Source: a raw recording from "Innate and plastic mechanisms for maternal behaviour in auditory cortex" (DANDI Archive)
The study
Isolated mouse pups emit ultrasonic distress calls, and virgin females can learn to retrieve pups while co-housed with a mother and litter. The authors imaged calcium in excitatory or inhibitory neurons of female auditory cortex during pure tones, pup calls and tempo-morphed calls, to ask how much of the sensitivity to calls is innate and how pup experience and oxytocin shape it.

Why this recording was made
It samples excitatory neurons in the left auditory cortex of a pup-experienced (co-housed) virgin female, mouse EV23 (C57BL/6), in vivo, while pup calls with changed intervals between syllables were played. Sound times are not stored; the session label suggests call '61f' and five stimuli, but its numbers are unexplained. Single grey two-photon panel: a cell brightens as calcium rises with firing; the indicator is not named. The clip runs 0 to 59.14 s, 232 frames about 0.256 s apart (3.9 Hz), from raw frames 1396-1629 of 2020. Running mean of 3 frames (0.8 s), 0.6 px smoothing, fixed contrast, gamma 0.7, enlarged 1.5-fold. No motion or bleaching correction; scale unknown; view may be rotated or mirrored.

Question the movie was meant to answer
Do excitatory neurons in this field change brightness while tempo-morphed calls are being played, and if so which cells, when, and singly or together?

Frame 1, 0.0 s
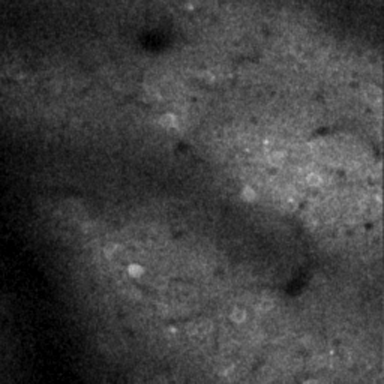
Excitatory neurons of the left auditory cortex lie here within a mesh of dendrites and axons. When such a cell spikes, calcium enters through voltage-gated channels and binds the indicator, so the soma brightens quickly and dims over roughly a second or more as calcium is cleared and the indicator unbinds; at 3.9 Hz, with averaging, single spikes blur into slow transients. Sound reaches these cells through the thalamus and local recurrent circuits, with inhibition normally keeping responses brief and sparse. The experiment asks whether cells in this pup-experienced virgin female respond when the intervals between call syllables are changed.

At this moment the field looks quiet or at baseline, though one frame cannot separate resting fluorescence from firing. Several somata appear as rings because the indicator fills cytoplasm and is largely kept out of the nucleus. Two more evenly filled cells, one beside the broad dark band and a brighter one across it, may carry indicator in the nucleus, be cut off-centre, or be active. Neuropil supplies the diffuse glow. The dark band is probably the shadow of a surface vessel, and the small dark spots are probably vessels in cross-section, so weak signal there need not mean silent neurons.

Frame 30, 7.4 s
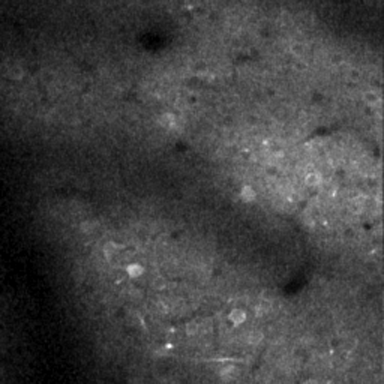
Single excitatory neurons appear to fire at different times here, rather than the population rising together. The ring-shaped soma in the brightest neuropil rises by nearly half within a second, peaks near 2.0 s and then fades over the next few seconds, as expected when a burst of spikes loads the indicator and calcium is then cleared. A cell near the lower edge, with a fine process beside it, nearly doubles near 4.9 s and is dimmer by 7.4 s. By then a ring-shaped soma across the dark band is brighter, with a short stub that is probably the base of a dendrite.

Short processes and puncta also light up around the lower cells; one punctum brightens near 4.5 s, weakens, then returns at 7.4 s, each time with the same few neighbouring segments. These could be the dendrite or axon of one neuron carrying calcium. Slight shifts in focus could also bring them into view, although the small vessels and ring-shaped somata around them change little. The evenly filled bright cell stays nearly steady, so high resting signal now seems likelier than a burst. Without sound times, call-evoked and spontaneous firing cannot be separated.

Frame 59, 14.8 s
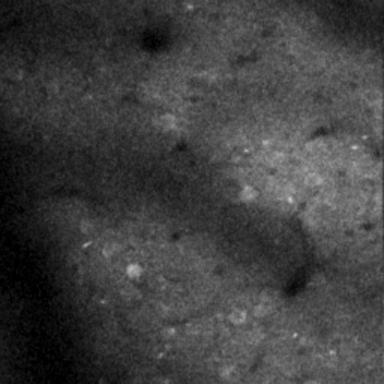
One excitatory neuron completes a calcium transient early in this interval, and then the cortex probably shifts through the imaging plane. The ring-shaped soma across the dark band, already brighter at 7.4 s, peaks near 8.5 s about 40% above its starting level and fades back by about 11 s. An adjacent ring-shaped soma changes much less, so a local burst followed by calcium clearance fits better than refocusing of the whole group.

Later changes are less certain. By 14.8 s the ring-shaped somata on both sides of the dark band have lost contrast together, and so have many small dark spots in the neuropil. Calcium leaving neurons would not erase unlabelled vessels or nuclei, whereas brain movement, with averaging across frames, would.

Thin neurites appear piecemeal: a punctum beside the evenly filled bright cell flares at 8.4 s, a curved process below it shows on and off until about 12.3 s, and another segment flares at 13.8 s. The two flares rise within about half a second and fade over the next second while nearby somata hold their outlines, so local dendritic or axonal calcium is at least as likely as fibres crossing the focal plane. The bright cell persists, consistent with high resting signal. No population-wide rise appears.

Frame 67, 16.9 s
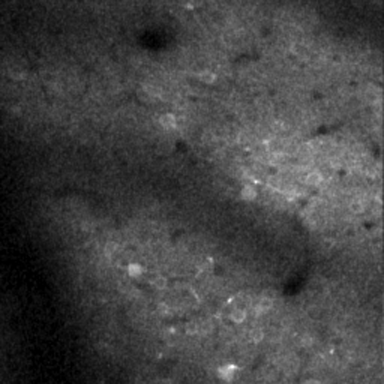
The lower-edge excitatory neuron probably fires a burst at the end of this interval, after the plane through the cortex has settled. From about 15.6 s, ring-shaped somata on both sides of the dark band and the unlabelled, capillary-like gaps regain their outlines together, which calcium cannot cause, so focus or stability has improved.

The lower-edge cell is still dim at 16.4 s and brightens by about 70% over the next half-second, when its surroundings are already sharp and change little. A burst of spikes loading the indicator therefore fits better than refocusing. It rose in the same way, with its fine process, near 4.9 s, so this is probably the same neuron firing again.

Between 16.4 and 16.9 s a thin process also appears beside the evenly filled cell at the band's edge, with a punctum at its end, and short neurite segments light up among the lower cells. The neighbouring somata keep their size and outline meanwhile. Calcium in dendrites or axons would explain the shared timing, perhaps through common input, although a small change in depth could still help expose such thin fibres. Most somata do not brighten.

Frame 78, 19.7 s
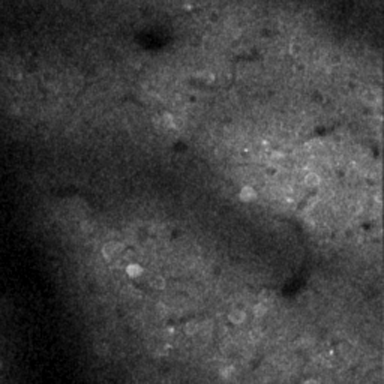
The lower-edge neuron now completes a convincing calcium transient, and nearby neurites probably carry calcium too. Its soma peaks near 17.2 s at about twice its resting level and fades smoothly, with a time constant of a little over one second, nearly reaching baseline by 19.7 s. That is the course expected when a burst ends and calcium is cleared, and the ring-shaped somata and capillary-like gaps around it stay in place throughout.

From about 17.2 to 18.2 s a long, curved neurite appears above the lower-edge cells, with short parallel segments nearby, and both are gone by about 19 s. They remain visible longer than the averaging alone would stretch one recorded frame, and unlabelled structures beside them do not shift. Calcium spreading along a dendrite or axon therefore fits well, although a small change in depth could add to the appearance of fibres this thin. They begin within half a second of the lower-edge burst, so they could belong to that neuron, to others sharing its input, or to unrelated fibres.

The two evenly filled cells persist, again suggesting high resting signal. Most other somata do not rise, so this is a local event and not a joint population response.

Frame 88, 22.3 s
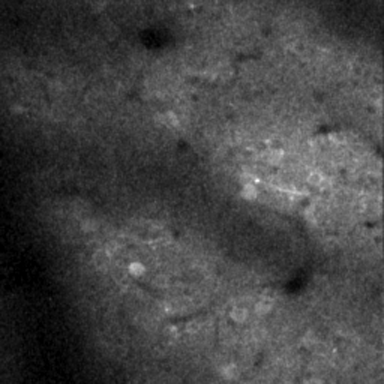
The cortex probably moves again through the imaging plane, so these excitatory neurons still give no clear sign of firing to a call. Around 21.0 s the ring-shaped soma in the brightest neuropil loses its outline within about half a second, then partly regains it, too fast for ordinary calcium clearance. A ring-shaped soma across the band looks more evenly filled by 22.3 s, as if cut away from its nucleus. From 21.5 s unlabelled, capillary-like gaps among the lower cells lengthen while short neurites appear nearby.

Between 21.8 and 22.3 s a thin dendrite or axon lights up beside the evenly filled cell at the band's edge, ending at a bright punctum. It is probably the fibre seen at 16.9 s, returning with a similar depth. Calcium entry confined to that neurite remains possible, but the adjacent soma does not brighten with it, and neighbouring somata show no shared rise.

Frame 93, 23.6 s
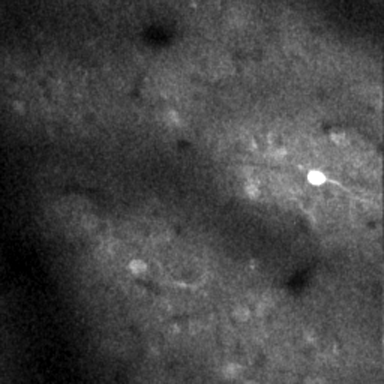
Two excitatory neurons probably fire within a second of each other, and the second gives the strongest burst so far. A soma beside a small vessel doubles its signal by 22.8 s, with a short process, and is already fading at 23.3 s. In the brightest neuropil, where the ring-shaped soma lay, a cell is faint at 23.0 s, a bright ring with a dark nucleus at 23.3 s, and saturated by 23.6 s. A process leaving that soma brightens with it and can be followed farther at 23.6 s, as expected if spikes travel back into a dendrite and open calcium channels there. The filled-in nucleus may simply be display clipping.

The cortex is also moving here, sideways and probably in depth: unlabelled vessels and nuclei smear between 23.0 and 23.6 s, the fibre with the punctum is gone by 23.0 s and a curved neurite appears among the lower cells. A brighter cell entering the plane therefore remains possible for either soma. For the second, the ring was in view before the rise and its own dendrite lights up with it, which favours firing. A slow decay after the tissue settles would strengthen this.

Arousal or a body movement could drive both the firing and the displacement. Most other somata do not join in.

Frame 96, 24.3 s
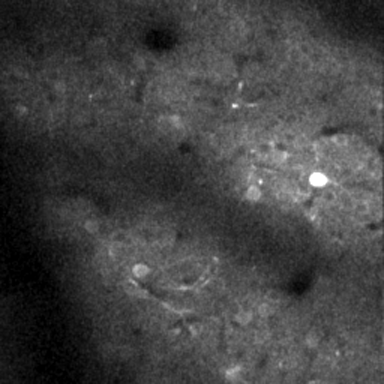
The neuron that brightened at 23.3 s holds its high signal, as expected if calcium from a strong burst is still loaded on the indicator or spiking continues. Its soma stays saturated to 24.3 s, so clipping hides any early decay. Its process shortens and dims after 23.8 s. Thin dendrites clear calcium faster than somata because they have more membrane for their volume, but the cortex is also moving. Dark nuclei and capillary-like gaps sharpen around the cell, the whole field shifts sideways, and curved neurites appear among the lower cells. A thin dendrite would leave the focal plane long before a soma does.

A punctum also reappears beside the evenly filled cell at the band's edge. If it is the one seen at 22.3 s, the plane is near that earlier depth, where this soma was not bright, which strengthens the case for firing. Bright neurite segments beyond this group, from 24.1 s, could be fibres entering focus or carrying calcium.

The soma beside the small vessel fades steadily, as after a brief burst, although lost focus may add to its fall. Two nearby neurons were therefore probably active in quick succession, with the second staying loaded much longer.

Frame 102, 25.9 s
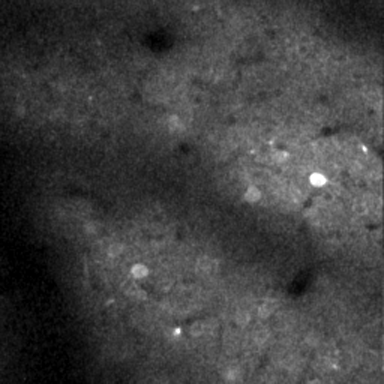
The neuron that probably burst at 23.3 s is slowly clearing its calcium. Its clipped area shrinks steadily after 24.3 s, and by 25.9 s the soma looks slightly smaller and less evenly filled, with a short, faint process still attached. A fall this slow fits a strong burst or continued spiking followed by calcium removal and indicator unbinding. A slight change in depth could also trim the soma, but nuclei and vessels around it are becoming sharper, so lost focus is an unlikely cause of the whole decline.

The curved neurites among the lower cells and the segments beyond the bright group fade from about 24.8 s, while a punctum beside the vessel near the bright neuron emerges and persists. These thin fibres could be carrying calcium or crossing the plane as the tissue settles.

A compact body among the lower cells more than doubles between 25.3 and 25.9 s. It was already faintly visible in the same place, and the capillary-like gap beside it stays put, so calcium entry fits better than a fibre drifting into view. Its small size suggests a dendrite running through the plane. The two evenly filled cells hold steady, and no other soma joins in.

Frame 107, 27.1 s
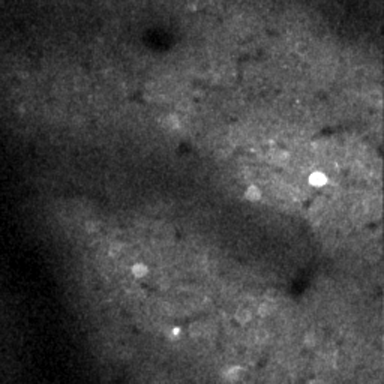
The neuron that probably burst at 23.3 s fires again before its calcium has cleared. Its soma is least evenly saturated around 26.6 s, then fills out and is almost fully saturated again by 27.1 s, nearly four seconds after it first brightened. The surrounding vessels and nuclei stay recognizable and only sharpen modestly, so renewed spiking reloading the indicator fits better than a change of focus alone, though clipping hides the true size of the rise.

The compact body beside the capillary-like gap stays bright through the interval, peaking near 26.4 s and dipping slightly around 26.9 s. Continued calcium entry into a dendrite running through the plane would explain this. Its dip does not exactly match that of the bright neuron, so a shared drive is not established.

The punctum beside the small vessel near the bright neuron fades by about 26.4 s, and ring-shaped somata among the lower cells sharpen from 26.9 s, the latter probably a focus effect. The lower-edge cell starts to brighten along one curved side at 27.1 s, too late in the interval to tell firing from refocusing. The two evenly filled cells stay nearly steady.

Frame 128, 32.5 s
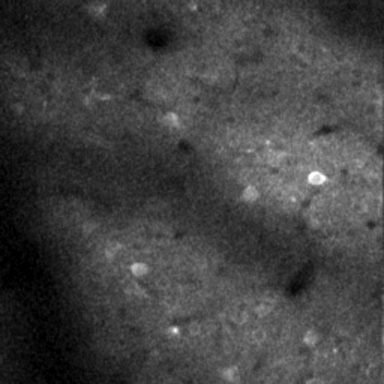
Several excitatory neurons now fire together, after an interval of more separate activity. The lower-edge cell flares first, doubling by 27.6 to 27.9 s with its fine process and fading over the next two seconds, and a few neurites near the bright neuron flare within half a second of it. The neuron in the brightest neuropil dims from about 27.6 s and by 29.7 s is a softer ring with its nucleus visible.

Between 30.2 and 31.0 s that neuron rises to saturation again with a process lit beside it. In the same second a lower soma more than doubles as its branching dendrites light up, the compact body beside the capillary-like gap climbs, a fibre brightens below the lower evenly filled cell, and two bodies at the edges of the field rise too. The ring-shaped somata and capillary-like gaps among the lower cells stay in place, so calcium entry explains this better than a depth shift. The branches of the lower soma fade by about 31.7 s while its soma takes about two seconds, as expected if dendrites clear calcium sooner.

Shared excitatory input or a brief change in arousal could recruit such a group, and so could a sound. The tissue moves only slightly at this time. The evenly filled cells and most somata do not join. Whether a call drives this stays unknown.

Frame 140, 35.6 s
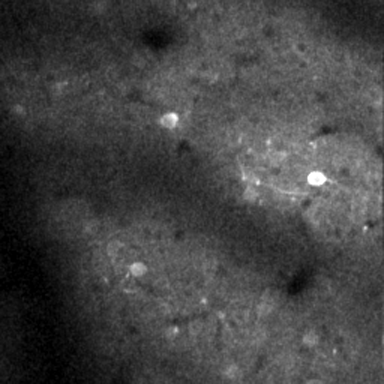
The neuron in the brightest neuropil probably goes through another cycle of calcium clearance and renewed spiking. Its soma dims to a ring with a visible nucleus by 33.5 s, brightens from 34.1 s, and nearly saturates by 35.6 s with a process lit beside it. Repeated cycles suggest intermittent bursting, though without sound times they cannot be tied to calls.

A second soma, beside the small vessel at the band's edge, stays faint until 35.1 s and is clearly brighter by 35.6 s. It may be firing too, but depth also changes: a long neurite with puncta emerges at 35.1 s and extends by 35.6 s, just as the evenly filled cell beside it dims and loses its outline. That fibre could carry calcium, but entry into focus explains both changes.

The compact body by the capillary-like gap dims from 34.1 s while the bright neuron recovers, weakening my suggestion at 32.5 s that they share input. Puncta in the lower field flare near 33.5 s, when that neuron is dimmest.

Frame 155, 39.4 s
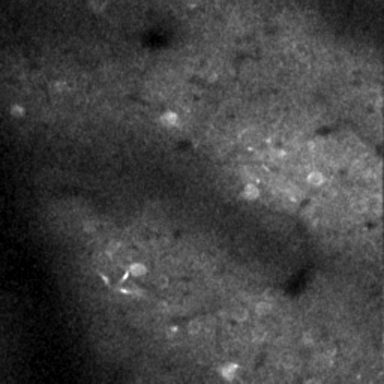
Two excitatory neurons show overlapping calcium transients here, and weaker signals accompany them. The neuron in the brightest neuropil dims steadily from near saturation at 36.4 s to a pale ring with a dark nucleus by 39.4 s, as expected when spiking stops and calcium is cleared. The soma beside the small vessel peaks around 36.9 s at about twice its earlier level, then fades with a time constant near 1.6 s but is still above its starting level at 39.4 s. This quick rise and slow decay makes my tentative reading of firing at 35.6 s more secure. A soma at the far edge, beyond this cell, also brightens from about 35.8 s and stays high, while the compact body by the capillary-like gap gives a small transient near 37.9 s. Shared input or coincidence could explain the overlap.

The long fibre is gone by 36.4 s and the evenly filled cell regains its outline, so focus probably explains that pair of changes.

The lower-edge cell nearly doubles between 38.1 and 38.9 s, as the two main cells decline, suggesting separate firing. Short neurites near the lower evenly filled cell intensify over the same second and begin to fade by 39.4 s while that soma stays steady, so calcium in dendrites or axons is likely, though a small depth shift could add to it.

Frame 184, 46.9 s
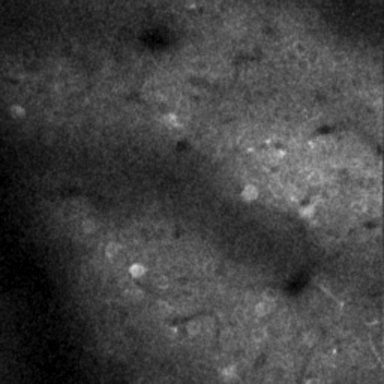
Calcium activity probably passes between individual excitatory neurons here, with no shared rise. A neuron beside the capillary-like gap at the band's edge, unresolved until 43.0 s, is bright by 44.3 s with two branching processes. The branches are gone by 45.6 s, while the soma holds a plateau to about 46.3 s and is dimmer at 46.9 s. A burst invading the dendrites, which clear calcium faster than the soma, fits this well, and the plateau suggests that some spiking continued. A depth shift could also bring thin branches in and out, but the nearby evenly filled cell stays nearly steady.

The soma beside the small vessel brightens again from 40.4 s, peaks near 41.0 s and fades to a weak patch by 45.6 s, so it probably fired a second, smaller burst before the first had fully cleared. The neuron that fired repeatedly in the brightest neuropil thins to a faint ring and shows no new rise, suggesting its bursting has paused. The lower-edge cell decays by 42 s with the short neurites, then makes a smaller rise at 44.3 s, less certainly through firing. New fibres at 46.9 s may have entered focus or carried calcium. None of this can be tied to calls.

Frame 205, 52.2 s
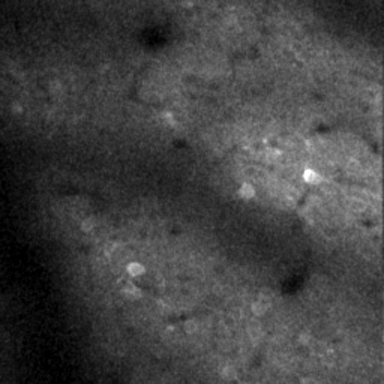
The neuron in the brightest neuropil ends its pause and begins another strong burst at the very end of this interval. Its soma is a faint ring with a dark nucleus from 47.6 to 51.2 s, then by 52.2 s is bright on one side, partly clipped and still unevenly filled, with a short tapering stub that is probably the base of a dendrite. The tissue shifts by a few tenths of a soma width at this onset, but the nearby evenly filled cell stays nearly steady, and the ring had been in view beforehand, so calcium entry fits better than a new cell crossing the plane.

The soma beside the capillary-like gap, still visible at 47.6 s, fades smoothly and is nearly lost by 48.6 s while structures around it keep their contrast, so calcium clearance is the likelier cause.

Below the lower evenly filled cell, a long neurite appears by 47.6 s, is brightest near 49 s and fades; by 51.2 s a neighbouring soma with short processes is clearer. Drifting focus could explain both, though local calcium remains possible. Nothing here can be assigned to a call.

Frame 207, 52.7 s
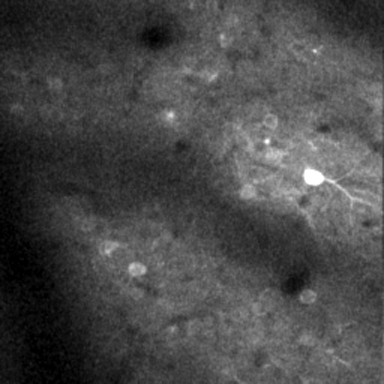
A group of excitatory neurons now begins to fire together, led by the one in the brightest neuropil, whose calcium rises through its dendrites as well as its soma. Its soma clips fully by 52.5 s with one thick process lit, and by 52.7 s that process can be followed through several branch points. Spikes invade dendrites within milliseconds, so this stepwise appearance reflects calcium build-up, frame averaging and perhaps focus, rather than the spike travelling outward.

At least five other somata rise over the same half-second: a ring beside the dark vessel at the band's edge nearly doubles, a ring above a bright punctum gains about half, and a third farther from the band, the soma beside the small vessel and a ring among the lower cells brighten too. Neurites light up elsewhere and the neuropil glow increases. This looks like a shared event, through common excitatory input or arousal, and a sound could also trigger it.

The tissue moves at the same time, the evenly filled cell at the band's edge dims, and some landmarks soften. A change of depth could therefore exaggerate these rises or reveal cells that were just out of focus, so how many truly fire needs their decay to decide. Most somata in the field do not brighten.

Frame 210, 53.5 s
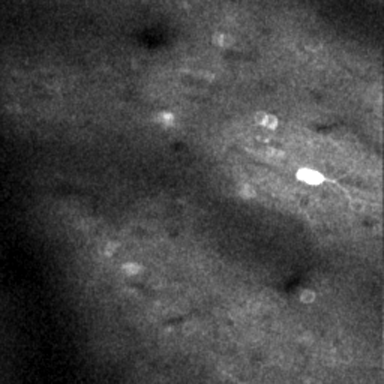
The group event continues while the cortex jerks sideways. The neuron in the brightest neuropil stays clipped throughout, so its calcium remains high, and its branching dendrites hold to 53.0 s, then dim and partly disappear by 53.5 s. Thin dendrites can clear calcium sooner than the soma, but loss of focus and smearing are likelier at this speed. Its elongation is not swelling: from about 53.2 s other somata also stretch or double in the same direction by more than half a soma width, as expected when averaged frames combine two tissue positions. The doubling lasts only as long as one displaced frame would after averaging, so the jerk was probably very brief.

The ring-shaped soma above the bright punctum therefore gains no partner; the overlapping rings are one cell recorded twice. That soma brightens by about a third between 52.7 and 53.0 s, before the doubling, while the punctum beside it fades. The soma beside the dark vessel, one farther from the band and the soma beside the small vessel also reach a first peak near 53.0 to 53.2 s. Their shared timing supports a common drive to several neurons, although the moving plane could still inflate the weaker rises. A brief body movement could accompany both the firing and the jerk.

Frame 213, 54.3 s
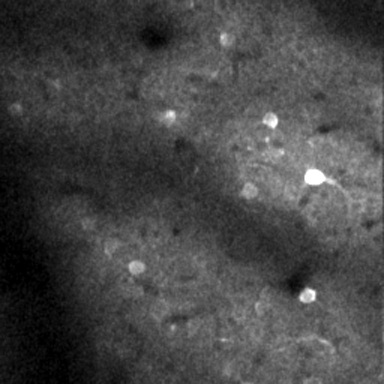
Members of the active group now rise a second time, while the neuron in the brightest neuropil is still loaded with calcium. The ring-shaped soma beside the dark vessel at the band's edge doubles between 53.5 and 54.3 s, its cytoplasm nearly clipping around a dimmer nucleus. It was already a clean ring of similar size, so calcium entry fits better than simple refocusing. The soma farther from the band peaks again at 54.0 s. With unlabelled landmarks around both cells close to their usual appearance, renewed spiking is the best reading.

The cortex settles after its sideways jerk. The doubled rings above the punctum become one soma at 54.0 s and the saturated neuron rounds up, supporting my reading of two averaged positions. That single soma looks brighter partly because its signal is no longer split. It remains more than twice its level before the event, so it is probably active too, but its surroundings are the most altered, and some of its brightness may be focus.

The saturated neuron keeps its main dendrite lit. A curved neurite appears near the lower edge by 54.3 s, through calcium or focus. Shared input, arousal or a sound could produce such a joint rise in a few cells.

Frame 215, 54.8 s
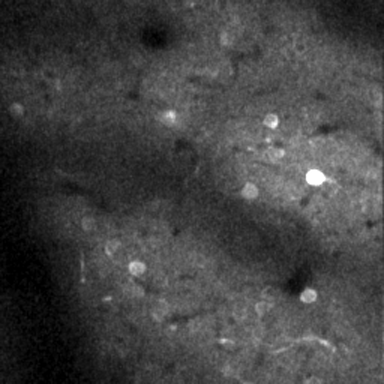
The active group begins to clear its calcium. The soma beside the dark vessel is still bright at 54.5 s, then drops to a paler ring by 54.8 s, a fall of about a quarter to a third from its peak. This is no faster than the decay of other somata in this field, whose time constants are one to two seconds, so the end of a burst explains it. The ring-shaped soma above the punctum and the one farther from the band dim over the same half-second, as expected if their firing stopped together, although a small drift in depth may add to the fall.

Meanwhile, thin neurites emerge beyond the lower evenly filled cell, and the curved neurite near the lower edge becomes longer and brighter, together with the short segments that accompanied it near 17.4 s. Their repeated joint appearance suggests that they belong to one axon or dendrite carrying calcium, or that they lie at the same depth.

The neuron in the brightest neuropil stays clipped, so its calcium is still high. Its main dendrite thins by 54.5 s and shortens to a faint stub by 54.8 s, through faster dendritic clearance, lost focus or both.

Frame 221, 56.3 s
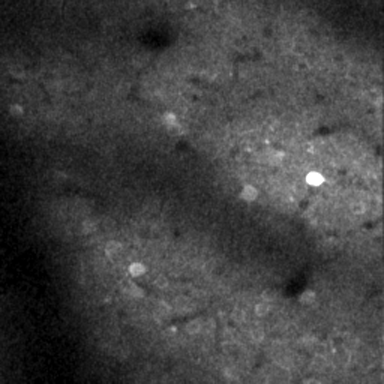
The smaller responders now finish clearing their calcium, while the leading neuron stays loaded. The soma beside the dark vessel at the band's edge fades step by step from 54.8 to 56.3 s, ending as a pale disc, while the vessel and the ring-shaped somata nearby keep much of their contrast. A decay with a time constant near 1.3 s fits a calcium transient, although focus may have exaggerated its size.

The ring-shaped soma above the punctum fades over the same time and is nearly lost by 56.3 s, while the punctum persists, and the soma farther from the band returns to its earlier level. These parallel declines fit a group of neurons that stopped firing at about the same time. Depth is drifting too, since a ring-shaped soma emerges near the saturated neuron from about 55.6 s, so part of the loss may be focus. The curved neurite fades by 55.8 s, through either process.

The neuron in the brightest neuropil stays clipped, with its dendrite reduced to a tiny stub. High somatic calcium outlasting the dendritic signal fits slower somatic clearance, continued spiking or a dendrite leaving focus.

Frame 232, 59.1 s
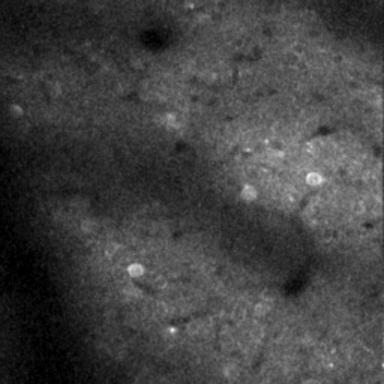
The neuron in the brightest neuropil now clears its calcium after its longest burst of this clip. Its soma is still clipped at 56.8 s, begins to show a dimmer centre by 57.3 s, and fades steadily to a pale ring around a dark nucleus by 59.1 s. The evenly filled cells stay nearly steady and the landmarks are stable, so loss of focus is an unlikely cause. About five seconds at the display ceiling suggests prolonged or repeated spiking.

A compact body beside the capillary-like gap among the lower cells gives its own transient: faint at 56.3 s, bright by 56.8 s, peaking with a halo near 57.3 s, then fading over two seconds. It is probably a dendrite cut in cross-section, though a small drift in depth could add to the rise. The soma beside the dark vessel fades nearly to background, completing its decline.

Over the clip, many neurons fired singly and at different times, but small groups rose together near 30.7 s and again from 52.2 to 54.3 s. Most somata never brightened clearly, so these were partial group events rather than a response of the whole field. Whether calls drove any of this remains unknown.

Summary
Excitatory neurons in this auditory cortex receive sound through thalamic and recurrent inputs, and inhibition usually keeps their firing sparse. Spikes admit calcium, so a soma brightens quickly and dims with a time constant of one to two seconds. Single cells fired from the start: the ring-shaped neuron in the brightest neuropil (2.0 s), a soma across the band (8.5 s) and a lower-edge neuron four times (5.1, 17.2, 27.9 and 38.9 s). From 21 to 24 s the cortex slid sideways and probably in depth, as a soma beside a vessel and then the neuron in the brightest neuropil brightened. The latter clipped at 23.6 s and rose again near 27, 31 and 36 s, then faded to a faint ring. Near 30.7 s it rose with a lower soma whose dendrites lit up, a compact dendrite-like body and two bodies at the field's edges. From 52.2 to 54.3 s it clipped again with lit dendrites while at least five other somata rose, during another brief movement, and most of these cleared by 56.3 s. One neuron by a capillary-like gap fired at 44.3 s, apparently alone. The two evenly filled cells stayed nearly steady.

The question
The movie answers this partly. Some excitatory neurons do change brightness, both singly and in small groups. Smooth decays while nearby vessels and nuclei keep their appearance show that many changes are calcium and not focus. The lower-edge neuron is a clear single case. The rises near 30.7 and 52 s are joint: more onsets coincide than expected if each cell's timing is shuffled, although some may be neurites of the same cell. Most somata stay unchanged, so neither is a whole-population response. Without sound times, none of this can be called a response to calls or to tempo. Movement leaves the 23 s rises and some members of the 52 s group less certain, and clipping hides the size of the largest events.

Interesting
1. One neuron stays high for several seconds at a time, far longer than its neighbours' transients. This could mean strong recurrent drive, state-dependent firing or unhealthy calcium handling. I am fairly sure it is active, but not why. Cell-attached recording, or imaging across silent and call trials, would test this.

2. The lower-edge neuron's four main transients, similar in size and decay, come 10.5 to 12 s apart, then no large one follows near 50 s. A repeating sound could pace them, but four events are too few to exclude chance. Aligning them to the stimulus times would decide. Branching dendrites that light up with somata at 31, 44 and 52 s and fade sooner suggest back-propagating spikes with faster dendritic clearance, though focus may contribute at 52 s.

3. The rises near 23 and 52 s coincide with tissue movement, whereas the group near 31 s comes with very little. Arousal or body movement may drive both firing and motion, or the mouse may move in reaction to a sound. In other mice, brief whisking with body twitches occurs both spontaneously and in response to tones, and modulates a subset of auditory cortical neurons (PMC13326863); locomotion has diverse effects on excitatory cells there, with sound-evoked responses reduced overall (PMC10499203). Pupil, running and sound-timed recordings, with motion correction, would test this.

